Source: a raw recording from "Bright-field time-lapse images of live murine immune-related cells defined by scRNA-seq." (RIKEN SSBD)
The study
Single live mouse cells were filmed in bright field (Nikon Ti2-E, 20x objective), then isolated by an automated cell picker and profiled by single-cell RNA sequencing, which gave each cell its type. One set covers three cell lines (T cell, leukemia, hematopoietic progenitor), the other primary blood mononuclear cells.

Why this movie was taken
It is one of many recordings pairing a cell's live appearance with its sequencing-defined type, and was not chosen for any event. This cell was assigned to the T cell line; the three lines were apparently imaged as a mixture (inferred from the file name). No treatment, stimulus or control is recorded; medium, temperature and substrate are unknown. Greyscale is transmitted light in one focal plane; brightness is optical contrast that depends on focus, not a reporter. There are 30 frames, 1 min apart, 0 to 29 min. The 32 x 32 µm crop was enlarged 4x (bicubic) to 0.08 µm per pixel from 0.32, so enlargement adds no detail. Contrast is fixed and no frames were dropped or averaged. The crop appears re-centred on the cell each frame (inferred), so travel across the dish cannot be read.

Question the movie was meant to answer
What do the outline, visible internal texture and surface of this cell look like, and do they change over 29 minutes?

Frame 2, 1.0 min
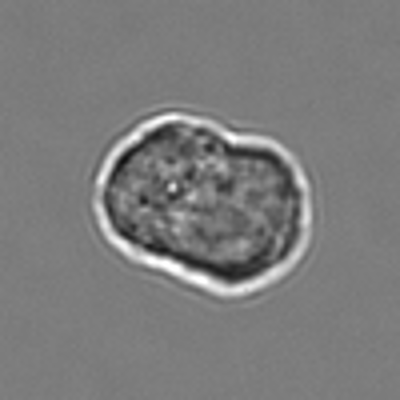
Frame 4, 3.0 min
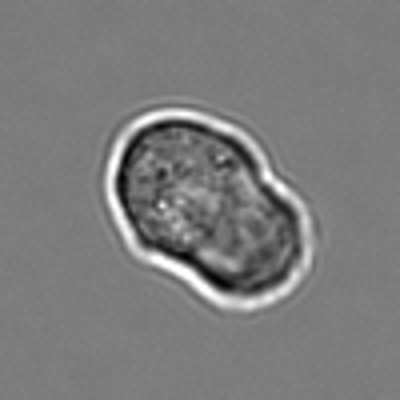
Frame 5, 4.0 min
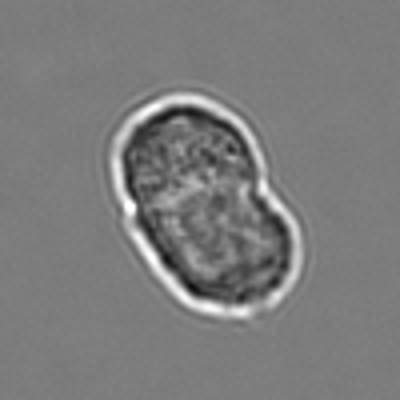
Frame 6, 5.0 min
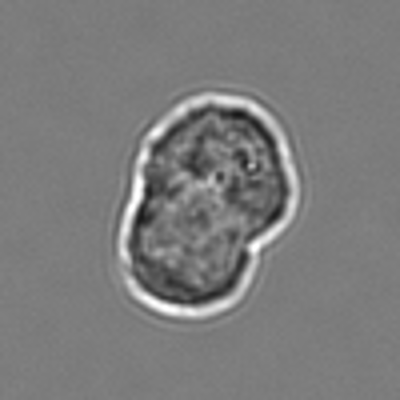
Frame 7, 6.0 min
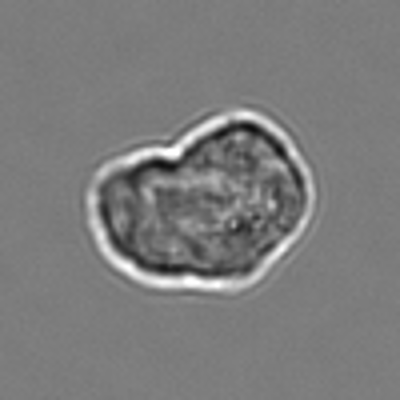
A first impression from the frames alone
The cell turns in two directional bouts of opposite sense, separated by a period of nearly fixed heading. Seen in frames: from about 1 to 6 min the inclusion-rich end swings by roughly half a turn in one sense. From about 20 to 25 min the cap swings by roughly 150-180 degrees in the opposite sense, then steps back by about 30-35 degrees at 26 min. Between about 12 and 19 min the tapered end keeps nearly the same heading. The notes recorded the single turns but not this pattern. By-eye readings suggest the dark flank body and the refractile point in the cap both move around the cell by roughly 80 degrees between 18 and 23 min while keeping a similar angle to each other (about 115 degrees at 18, 21 and 23 min, less at 22 min). That favours turning of the whole cell over a shape wave. Inference: the cell may swivel on a small contact, driven by its own cortical flow or by uneven protrusion. Drift in the medium remains a plain alternative, because travel was removed by re-centring.

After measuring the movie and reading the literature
A T cell turns one way, then back
In half an hour one mouse T-line cell turned at least 145 degrees clockwise, kept a roughly steady heading, then turned about 158 degrees the other way, while its image also moved across the camera; whether the cell or its surroundings caused the turns is untested.

Whether this cell turned by itself is untested: no neighbour is in view, and frames are a minute apart. What can be said concerns one cell with two bouts in one movie.

The turning is there. The fitted long axis goes clockwise by 145 degrees over frames 3-7, and possibly 197 if two nearly round frames are trusted. Over frames 13-21 it ranges 27 degrees, though several of those fits depend on threshold. It then goes 158 degrees counter-clockwise in five steps and back by 28. Outline overlap gives the same steps. Shuffled steps rarely give a second run this large (p 0.002-0.003), but the largest alone is not rare on firm steps (p 0.08), and the cell was chosen for the pattern.

The contents turn too, imperfectly. The cap inclusion turns 141 degrees while the axis turns 127; the flank body turns 104 against 158, and the two end 42 degrees apart instead of about 108-124. Texture supports 7 of 9 bout steps, with weak correlations. The cell turns and reshapes together.

The first reader thought of a swivel on a small contact and noted that re-centring hides travel. A faint background pattern partly restores it. It links 127 of 130 accepted frame pairs, and closes 28 of 28 three-frame checks in each of five other movies. Two movies from different plates share the pattern strongly, so it belongs to the camera or optics. Travel is therefore relative to the camera and includes any stage movement. The cell's image moved 65 um net, up to 12.5 um in a minute; steps in the other movies stay near or below 6.4 um.

Eight of the nine largest steps point to the lower right, off the cell's axis, which suggests passive transport or stage jumps. Several results go against that as the cause of turning: the ninth points the other way; two of five late-bout steps point up and left; the two steps at 19-21 came without turning; and turn size does not correlate with travel (p 0.14). The early frames travel along the axis, as a crawling T cell would.

A loosely attached cell that reshapes, crawls at times and is moved at times is the best reading, about 50%. Active reversing rotation is possible but not supported. None of five other movies repeats the paired bouts, but four are too round for a fair test. The record has no motion analysis. The nearest opened paper, PMC2808253, reports frequent turning of T cells after microtubule loss; what is left as new is one descriptive case.

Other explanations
1) Purely passive turning by flow or disturbance, about 22%. For: common heading of large steps. Against: fast steps without turning at 19-21; 60 deg of turning at 21-23 with 1.5-1.6 um steps.
2) Active crawling with steering, about 15%. For: frames 1-4 travel near the axis (off-axis 6-24 deg), smooth end leading; lamella-like lower edge in frames 13-16. Against: no axis alignment over all steps above 1 um (p 0.14; an earlier p 0.048 in a check omitted restored steps).
3) Swivel on a small contact by cortical flow (first reader), about 8%. For: low travel at 21-23. Against: image steps of 5.5 um in the early bout, up to 12.5 um in the late. Not decisive, since stage movement could make these.
4) Shape or constriction wave without body turn, about 5%. For: flank body lags the axis by 54 deg; texture fails at 5->6 and 24->25. Against: cap body and outline turn together.
5) Projection and sampling. One plane and one frame a minute: tilting or rolling out of plane could look like part of a turn, and a hidden extra turn or reverse path between frames is not excluded. Cropping removes travel but does not rotate the image; enlargement adds none; no averaging was done. Raw-data handling therefore does not make the turn.

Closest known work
Nearest opened: PMC2808253 (passages): T cells on ICAM-1; nocodazole gives unstable polarity, blebbing and frequent turning. Same: T cells changing polarity. Different: drug-treated, migrating cells; the passages do not describe paired opposite body rotations. Left as new: one untreated T-line cell with two opposite body turns, n = 1.
PMC7237209 (passages): slower T cells turn more often in vivo; about track direction, not body angle.
PMC12148041 (passages): Drosophila fat body cells, stop-and-go random-walk swimming, mean maximum speed 6-7 um/min; no body rotation in the passages read.
Abstract only, not opened: PMC3305346 (curvature waves in Dictyostelium), PMC3212573 (walking, gliding, swimming), PMC13503823 (endo-lysosomes at the T cell uropod).

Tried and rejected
Long-axis skewness as polarity marker: too small to use. Texture rotation in the middle period: ambiguous. Turn against travel: rho 0.28, p 0.14; the earlier 0.37, p 0.056 lacked steps. Pairwise matching at 19->20, 20->21, 24->25 was weak; a wrong 22 um upward guess was replaced by mosaics. Negative control for mosaics: four used links have z ratio 1.77-2.47 and A-B-C closes exactly; 20 main-to-other pairs all have ratio 1.17 or less. The A-D and B-D matches (1.13, 1.05) are no better than that control and were not used, so the step 24->25 rests on one link (C-D, 2.47). My first report said the pattern's origin was unknown and that large late steps kept one heading; both are corrected here.

